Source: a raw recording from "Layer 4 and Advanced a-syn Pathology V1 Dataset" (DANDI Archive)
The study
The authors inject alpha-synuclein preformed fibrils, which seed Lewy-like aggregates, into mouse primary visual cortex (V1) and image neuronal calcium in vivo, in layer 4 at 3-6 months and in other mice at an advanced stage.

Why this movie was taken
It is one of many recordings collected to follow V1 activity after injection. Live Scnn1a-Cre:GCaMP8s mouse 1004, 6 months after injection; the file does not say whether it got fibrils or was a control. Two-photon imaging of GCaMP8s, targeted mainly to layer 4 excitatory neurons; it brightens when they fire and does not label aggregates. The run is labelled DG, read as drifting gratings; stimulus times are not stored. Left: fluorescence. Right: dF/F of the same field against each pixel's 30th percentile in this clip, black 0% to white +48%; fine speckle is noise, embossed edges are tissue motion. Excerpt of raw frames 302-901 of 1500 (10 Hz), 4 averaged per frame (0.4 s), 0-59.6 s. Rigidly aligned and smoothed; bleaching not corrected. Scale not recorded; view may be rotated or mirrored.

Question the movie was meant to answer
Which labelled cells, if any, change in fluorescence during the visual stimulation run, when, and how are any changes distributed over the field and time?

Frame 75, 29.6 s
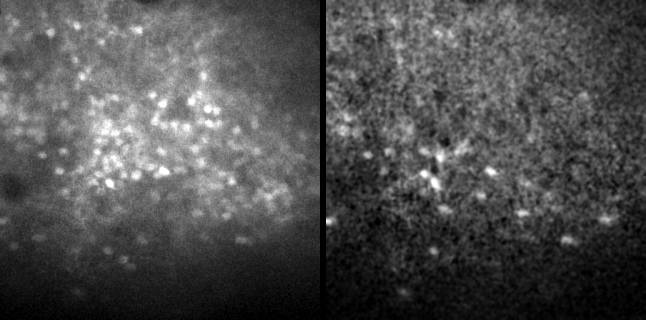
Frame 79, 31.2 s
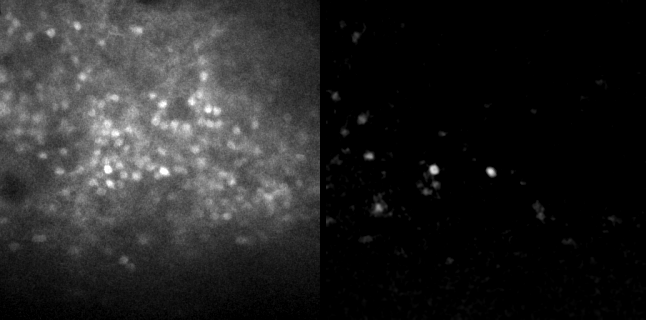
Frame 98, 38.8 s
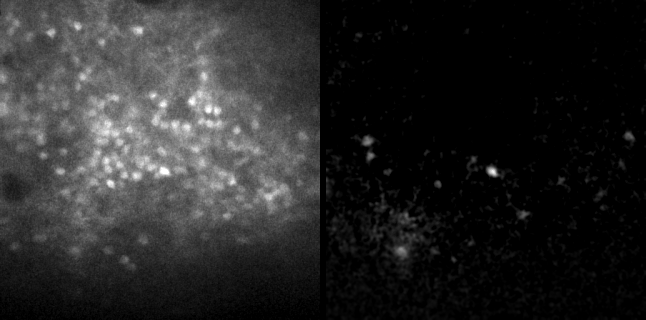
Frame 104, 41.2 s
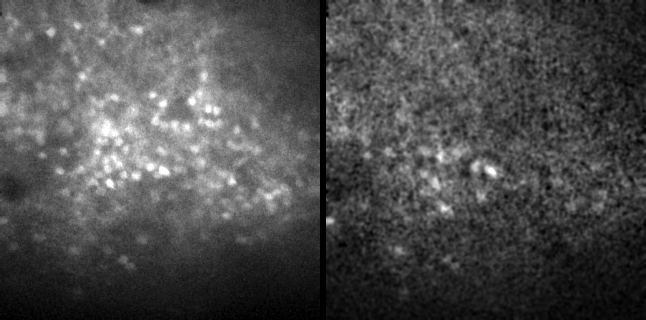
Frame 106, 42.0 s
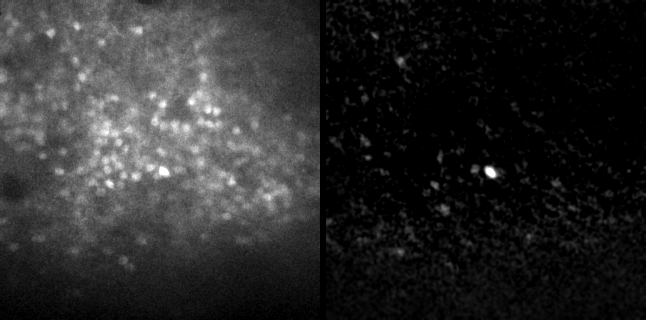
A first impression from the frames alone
The same group of neighbouring layer 4 cells seems to be recruited again at 29.6–30.4 s and 40.8–41.2 s, with part of it at 27.2 and 37.2 s. Seen: the bright spots in the close-ups at 29.6 and 41.2 s have nearly the same constellation: the lower-edge neuron, a cell below it, a pair toward the near side and two or three cells above. Part of that set is present at 27.2, 30.4 and 37.2 s. At 10.0 s a strong diffuse rise shows no such set. The notes describe the two recruitments separately and do not ask whether the members repeat. Inference: a co-tuned or recurrently coupled ensemble may return when a preferred grating repeats. The main rival is a repeated small focus shift that brings the same slightly out-of-plane somata into view each time. Movement is evident at 40.8 s, and dark patches accompany 29.6 s.

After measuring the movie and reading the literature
Same visual neurons light up twice, 11 seconds apart
About half of a small group of active spots in a mouse's visual cortex brightened together twice, about 11 seconds apart, most simply because a similar moving pattern was shown again, although the stimulus times were not saved to prove it.

What cannot be tested comes first: stimulus times, treatment and a z-stack are missing, so the cause of this recurrence is inferred.

The first reader saw the same cluster of layer 4 cells brighten twice. For the two main moments that holds. Of the 15 strongest spots at about 29.2-30.4 s, 7 returned at about 40.0-41.2 s; in reverse, 8 of 15 had been active before. None of 113 other windows did as well in either direction, the best being 5. Pixel similarity, after removing local background and the diffuse signal, lies at the 99.96th percentile. But only half the members repeat, and three of the seven returning spots lie outside the lower cluster, so "neighbouring" is only partly right. An independent list of regions found only two shared, and by that measure other pairs of moments are equally alike. The partial events are weak: one of nine core spots at 27.2 s, two at 37.2 s. A better partial return, three of nine at 53.2-54.0 s, was overlooked. The diffuse flash at 10.0 s carries none.

A focus shift is the main rival. Residual movement was at most 0.06 pixel and similarity survived non-rigid correction; badly registered frames gave a different pattern. Against that, nine shared dim spots and a modest correlation among other cells remain unexplained. A shared neuropil rise is unlikely, since equally strong rises lack the core spots. Frame averaging can stretch spots but could not make the same ones appear at two separate times; the excerpt simply offers few repeats.

The recording appears to hold a clock. Population patterns resemble one another most at multiples of 4 s, and this persists after the diffuse signal is regressed out. A peak at 3.9-4.0 s appears in all three other gratings runs, clear in one, weak in one and marginal in one, and in neither spontaneous run. Two other statistics did not support the clock: summed population power, and an independent-shift shuffle that proved unspecific. The second event also came about 1 s early for three full cycles, and spontaneous runs contain repeated patterns too. Ordinary tuning, with a similar grating returning, remains the best reading, at about 0.70. Recurrent coupling and fibril effects are untested.

The record reports no such result and no paper was found. Repeated co-active ensembles under gratings, with selectively inactivated cells, are described in mouse V1 layer 2/3 (PMC11015011), and weak local clustering of tuning is known (PMC4974656). What remains is one pair of events in layer 4: real, but expected.

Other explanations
1. Focus shift or movement revealing the same cells: about 0.12. Against: residual local shift <=0.06 px; flow 0.15-0.20 px, within the normal range; motion and contrast regressors explain <=3.4%; r=0.30 after non-rigid correction (99.9th percentile); six worst-registered frames correlate -0.10 to -0.19 with the first event; only 2 and 1 of 80 high-contrast somata fall below z -3, against 13 and 10 in two of six motion frames (the other four: 2-6). For: 9 shared dim spots, the maximum among window pairs (median 2); after correction non-core somata still correlate 0.373, about the 95th percentile; elongated spots in frame 103; no z-stack.
2. Shared diffuse (neuropil) rise or normalisation artefact: about 0.04. For: both events sit on diffuse peaks (+10%, +15%). Against: survives regression; diffuse frames 16, 26 and 41 show 0 of 9 core spots.
3. Spontaneous or state-driven return of a coupled group: about 0.12. For: about 1 s off the clock; repeats in spontaneous runs. Against: the 4-s rhythm.
4. Fibril-related synchrony: <0.02; treatment unknown.
PROCESSING: averaging 4 frames can hide motion within 0.4 s and stretch spots, but cannot place the same spots at two separate times. The percentile baseline only rescales pixels; a local-background and rolling baseline gave the same result. Excerpting (600 of 1500 raw frames) limits the number of repeats: only two strong events are visible. Rolling baseline depresses similarity at lags below about 10 s.

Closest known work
Nearest: PMC11015011 (opened; passages). Awake mouse V1, two-photon, gratings in random order for 2 s; groups of cells repeatedly co-activate with high orientation selectivity, alongside selectively inactivated cells. Same: a co-active subset recurring during gratings, possibly with dim cells. Differs: layer 2/3, stimulus known, many repeats, no fibrils. Left as new: only the layer 4 setting in a fibril study, with one pair of events and unknown treatment; no new principle.
PMC4974656 (opened; passages): tuning similarity falls with distance (about 38 um). Upper-layer cells; scale unknown here.
PMC4040453 (opened; passages): response reliability and correlations over repeated gratings, anaesthetised; reports no distance dependence of preferred direction.
PMC5519560 (abstract only): neuropil is reliably driven by gratings.
PMC8643497 (opened; passages): intrastriatal fibrils raise pairwise correlation during whisking; different test, and region somatosensory.
PMC11785254 (opened; passages): cortical fibrils raise spiking rates; no matching observation in the passages read.

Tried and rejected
- Population power at 4 s: not above shuffle.
- Independent-shift null for 4-s amplitude: not specific; replaced by comparison with other periods, before and after diffuse regression.
- First similarity estimate without rolling baseline (r=0.44): slow drift made frames 63-107 alike.
- Core spots chosen from both events: circular; one-event selection used for the claim.
- Independent regions miss cells of low static contrast, finding only 2 shared.
- My earlier 'about 9 of 15' for the reverse selection is corrected to 8 of 15.

